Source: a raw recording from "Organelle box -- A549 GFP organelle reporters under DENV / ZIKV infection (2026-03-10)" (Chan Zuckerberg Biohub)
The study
Live A549 human lung adenocarcinoma cells, each well carrying one GFP-tagged organelle marker, were imaged in 3D every 6 h on a spinning-disk confocal in dengue-infected, Zika-infected and two uninfected wells. The collection allows organelles to be compared between conditions. For this marker there are 16 dengue fields (well C5), 16 Zika fields (D5) and 29 uninfected fields (A5, B5).

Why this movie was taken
It is one dengue field from C5, not chosen for what it shows. Left: GFP-tagged G3BP1, a stress-granule marker, as a maximum projection that may not span the cells' whole depth (gamma 0.7, fixed contrast; brightest parts can saturate). Right: label-free phase of the same field, one plane. Four frames, at 0, 6, 12 and 18 h after the first; filming began a few hours after virus was added (exact delay and dose not given). Scale 0.353 µm per pixel, each panel about 210 µm wide. No channel reports which cells are infected. Cells can move, divide or detach unseen between frames; bleaching, drift and focus are uncorrected. Fields of one well may overlap and are not independent replicates.

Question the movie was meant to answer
Does the distribution or brightness of G3BP1-GFP, or the cells' appearance in phase, change over 18 h in a dengue-infected well, in which cells, and how does this compare with uninfected wells?

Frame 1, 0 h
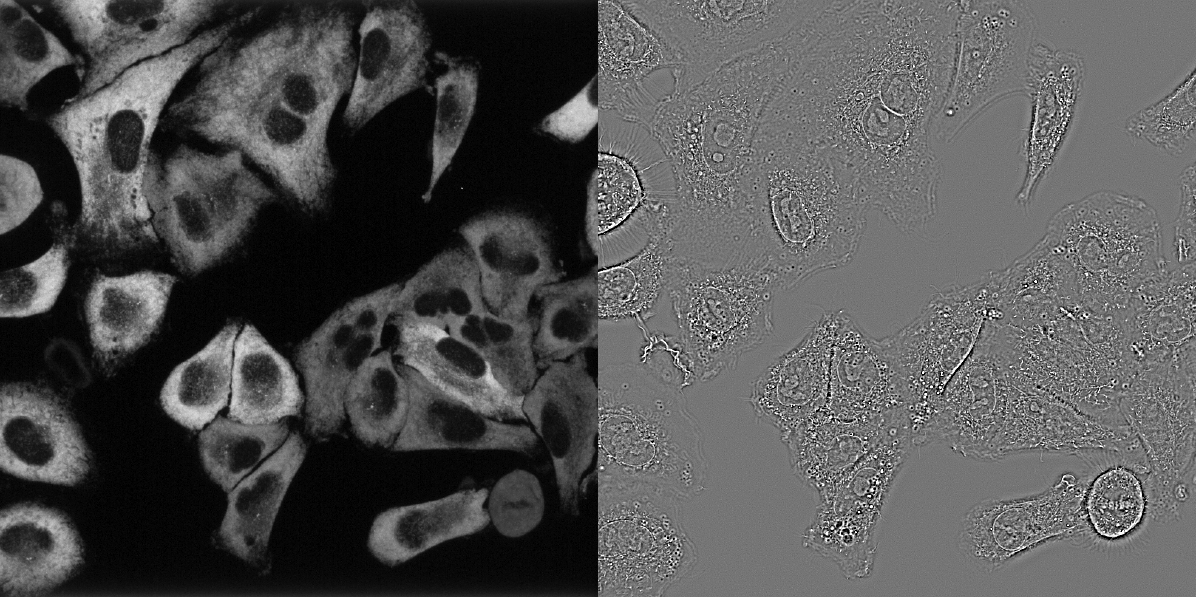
G3BP1 is a cytoplasmic RNA-binding protein. When translation initiation stalls, for instance after PKR senses viral double-stranded RNA and phosphorylates eIF2α, mRNAs shed their ribosomes and G3BP1 binds and cross-links them into stress granules. Dengue replicates on remodelled ER membranes and could trigger this response. In other work, however, flaviviruses often suppress granules, and dengue-2 subgenomic RNA binds G3BP1 itself. The experiment therefore asks whether G3BP1 condenses, changes in level or stays dispersed as infection proceeds, and an absence of granules would not mean an absence of virus.

A few hours after virus was added, G3BP1 is in its dispersed, unstressed-looking state. It fills the cytoplasm, is largely kept out of nuclei and forms no large, bright granules; the faint specks in some cells are too small and weak to call stress granules. Small dark holes beside one nucleus are probably vesicles or lipid droplets that exclude it. Neighbours differ severalfold in brightness, most likely because they express the tag unequally.

The culture is spread and still proliferating: a rounded cell at the lower edge of the cluster carries a metaphase-like chromosome plate, which excludes G3BP1. Another rounded cell, anchored by retraction fibres, is probably mitotic too. Nothing here identifies infected cells.

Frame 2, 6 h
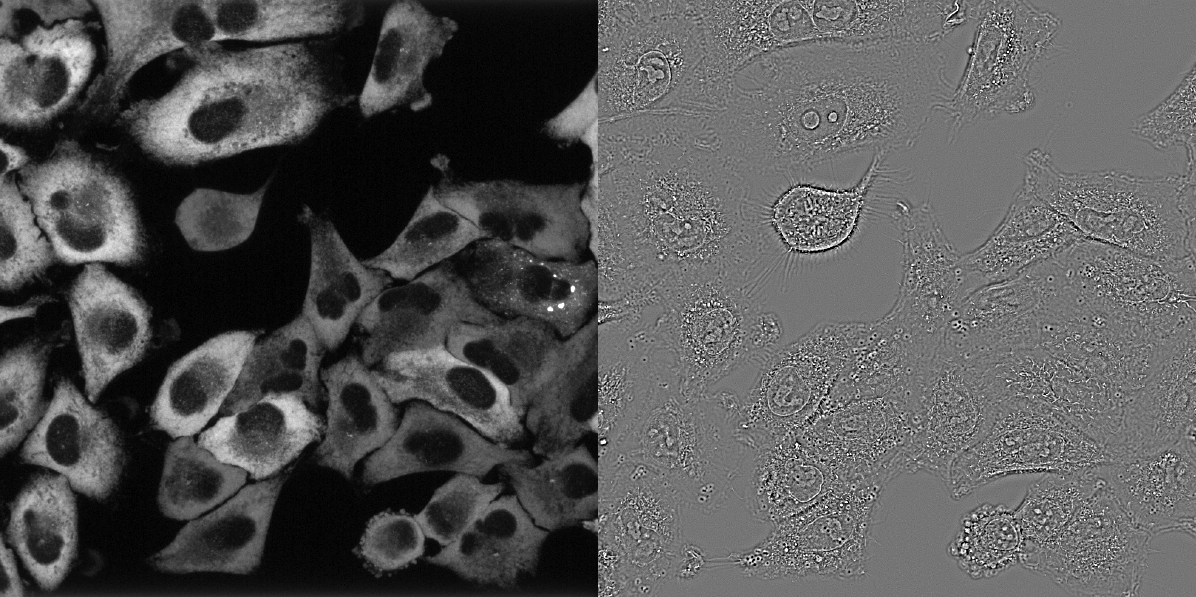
One cell has now condensed its G3BP1 into stress-granule-like bodies. This dim cell at the right of the cluster carries several bright condensates, the largest about 2 µm across, around its dark nucleus, plus finer specks, while its neighbours keep G3BP1 dispersed. Stalled initiation, through PKR sensing viral RNA or an unrelated stress, would produce this by releasing mRNA for G3BP1 to cross-link. A second route exists: in other A549 work, double-stranded RNA activates RNase L, and G3BP1 then gathers into smaller bodies that are not true stress granules (PMC7008361). G3BP1 alone cannot separate the two. The cell still looks flat and attached in phase. In three uninfected fields no cell shows such condensates at this time, which makes a link to the dengue well more likely, but nothing shows that this cell is infected.

Division continues: a cell in the upper gap has rounded on retraction fibres, with rod-like chromosomes in phase and G3BP1 penetrating its blurred nuclear region, as in early mitosis. Where the metaphase cell and its elongated neighbour sat, there are now three cells, so it has probably divided, though which two are the daughters is unclear. One of the three is rounded and covered in small blebs around an intact, nucleolated nucleus, without large granules. Blebbing alone need not mean injury: a spread-out uninfected cell shows it too.

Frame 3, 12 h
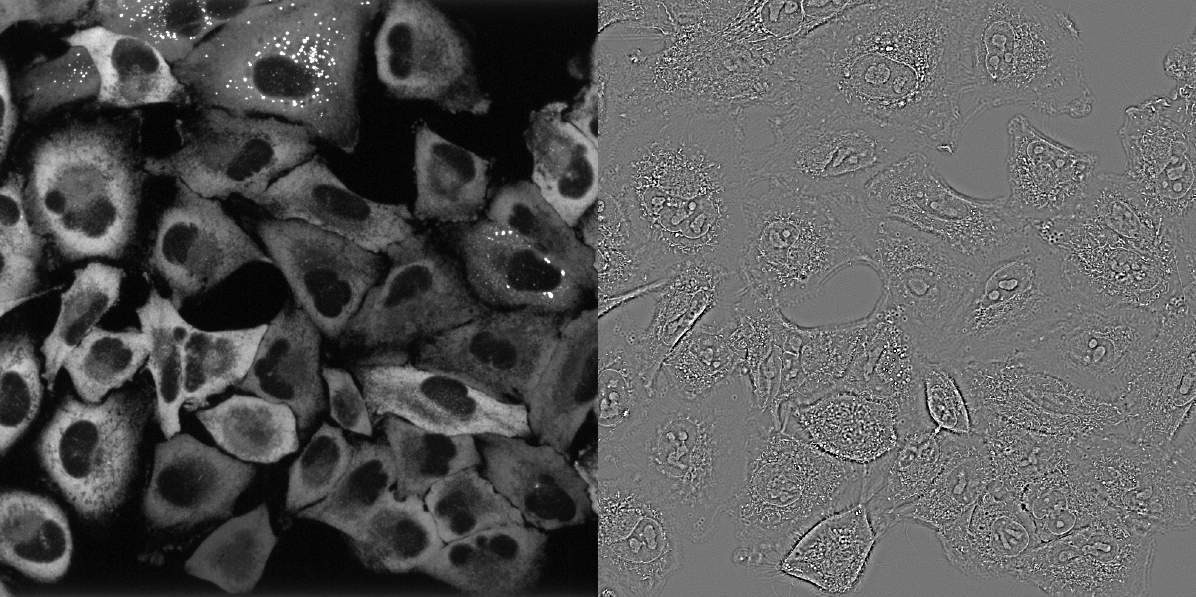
Condensation has spread beyond one cell: G3BP1 has gathered in at least two more, the large cell at the upper edge and its probably binucleate neighbour. The large cell, probably the bright, granule-free one at 6 h, now holds dozens of separate round bodies, typically about 1 µm and at most about 2 µm across, densest on one side of its nucleus, while its diffuse G3BP1 has fallen to less than half. Dispersed cells dim much less, so bleaching cannot explain it; recruitment from the cytosol could contribute, as could cell thinning or reduced expression. The first responder still carries a few condensates, suggesting persistent or recurrent stress. Adjacent cells stay dispersed, so the trigger acts cell by cell, as uneven infection with PKR or RNase L sensing would, though none of these is shown. Small, round, separate bodies would suit RNase L-dependent bodies as well as stress granules. Three uninfected fields still show no such cells.

Proliferation continues. The early-mitotic cell is gone, and two similarly dim spread cells nearby are probably its daughters. Two more cells, one at the bottom and a brighter one just above it, have contracted and lost their clear nuclear exclusion, and are probably entering mitosis. A spread, normal-looking cell now occupies the blebbed cell's place beside the same two neighbours, so that cell has probably respread rather than died.

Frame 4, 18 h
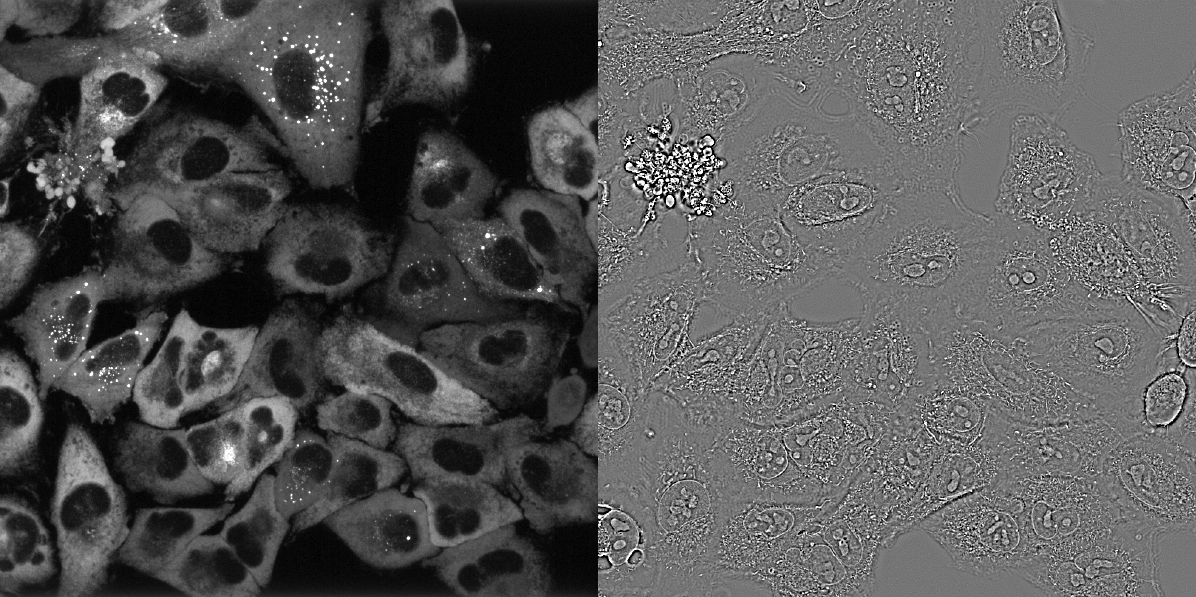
The response now recruits further cells while earlier responders persist. Two adjoining cells at the left, granule-free at 12 h, hold dozens of small condensates, many clustered beside the nucleus, and their diffuse G3BP1 has fallen by roughly half, more than in a dispersed neighbour. The large upper cell and the first responder still carry bodies; a dim cell touching the first responder and two lower cells have gained small ones. One of these two lies where the blebbed cell respread. Most other cells remain dispersed.

In about five cells, G3BP1 instead gathers into a broad, mottled patch beside or within a hollow of the nucleus, unlike scattered granules. The brightest patch is in one of two adjoining bright cells that have replaced the bright contracted cell and are probably its daughters. In other work dengue gathers remodelled ER into a perinuclear replication compartment (PMC10754076), so an association is plausible but unproven. Lobed nuclei, or a paler zone inside their hollow, are no sign of infection by themselves, because uninfected cells have both.

The large, bright, granule-free cell at the upper left is gone; blebbed remains with small G3BP1 specks lie there, probably that cell dying by apoptosis. The contracted bottom cell is also replaced by spread cells, consistent with division. Three uninfected fields from two wells show neither multi-granule cells nor bright mottled patches through 18 h, whereas two other dengue fields show both, so these changes exceed the background in the fields compared.

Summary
G3BP1 normally disperses through the cytoplasm. When translation initiation stalls, it binds the released mRNA and condenses it into stress granules; in A549 cells, RNase L activated by double-stranded RNA can instead gather it into smaller bodies (PMC7008361). At 0 h all cells held dispersed G3BP1 with no large granules. By 6 h one dim cell had bright condensates beside its nucleus. By 12 h the large upper cell and its probably binucleate neighbour had joined it, the large cell with less than half its diffuse G3BP1. By 18 h two adjoining left-hand cells and about three others carried condensates, earlier responders kept theirs, and about five cells gathered G3BP1 into a mottled juxtanuclear patch. Most cells stayed dispersed throughout, so the trigger acted cell by cell. Sensing of viral RNA through PKR or RNase L would fit, but infection was not reported. Meanwhile the culture kept growing: a metaphase-like cell at 0 h, an early-mitotic cell at 6 h and two contracted cells at 12 h were probably all replaced by daughters. A cell blebbing at 6 h probably respread; one bright cell, granule-free at 12 h, had probably died by apoptosis at 18 h.

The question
G3BP1 distribution clearly changes in a minority of cells: none with large granules at 0 h, one at 6 h, about three at 12 h and about eight at 18 h, plus the patches. Three uninfected fields from two wells, shown at the same contrast, contain no multi-granule cell and no bright mottled patch at any time; two other dengue fields from this well contain both, starting with granules by 6 h. The change therefore exceeds background in the fields compared, although all dengue fields come from one well, so a well effect is not excluded. Diffuse G3BP1 falls by half or more in the clearest responders, compared with about a sixth in dispersed cells followed over the same intervals; thinning and uncertain tracking limit that reading. Fields dim modestly in uninfected wells too. In phase, granule-bearing cells remain spread and attached; the main changes are mitotic rounding, crowding and one probable death. Lobed nuclei and blebbing occur without infection. The movie cannot say whether responders are infected; scoring all 29 uninfected fields blind, with an infection marker, would settle frequency and cause.

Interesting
1. G3BP1 gathers into a juxtanuclear patch in about five cells at 18 h, sometimes inside a nuclear hollow. It could mark association with dengue replication membranes, or granules collecting near the centrosome. Confidence is high for the patch and moderate that it is specific to the dengue well, since uninfected fields show only small single specks or a diffuse pale zone there; it is low for the cause. Staining for dsRNA, NS3 and pericentrin would discriminate.

2. The condensates may not all be stress granules. Most are round, separate and about 1 µm across, and dengue-infected A549 cells often activate RNase L (PMC8177694), which favours small G3BP1 bodies over true granules. Other work also finds that dengue suppresses stress granules (PMC5225315). They seem to persist: the first responder has them at 6, 12 and 18 h, the large upper cell at 12 and 18 h, unless cycles were missed by 6 h sampling. Confidence is moderate for persistence and low for identity. Imaging every few minutes, TIA1 and poly(A) staining, and RNase L or PKR knockouts would test it.

3. Tag level alone does not predict condensation: the first responder was dim, the large upper and left-hand responders were bright beforehand, and many equally bright cells lacked granules. The probable apoptotic cell had none at 12 h, so granules might protect, but its remains contain small specks and a 6 h gap precedes them. Confidence is moderate for the mismatch and very low for protection. Tracking cells with infection and caspase reporters would test this.

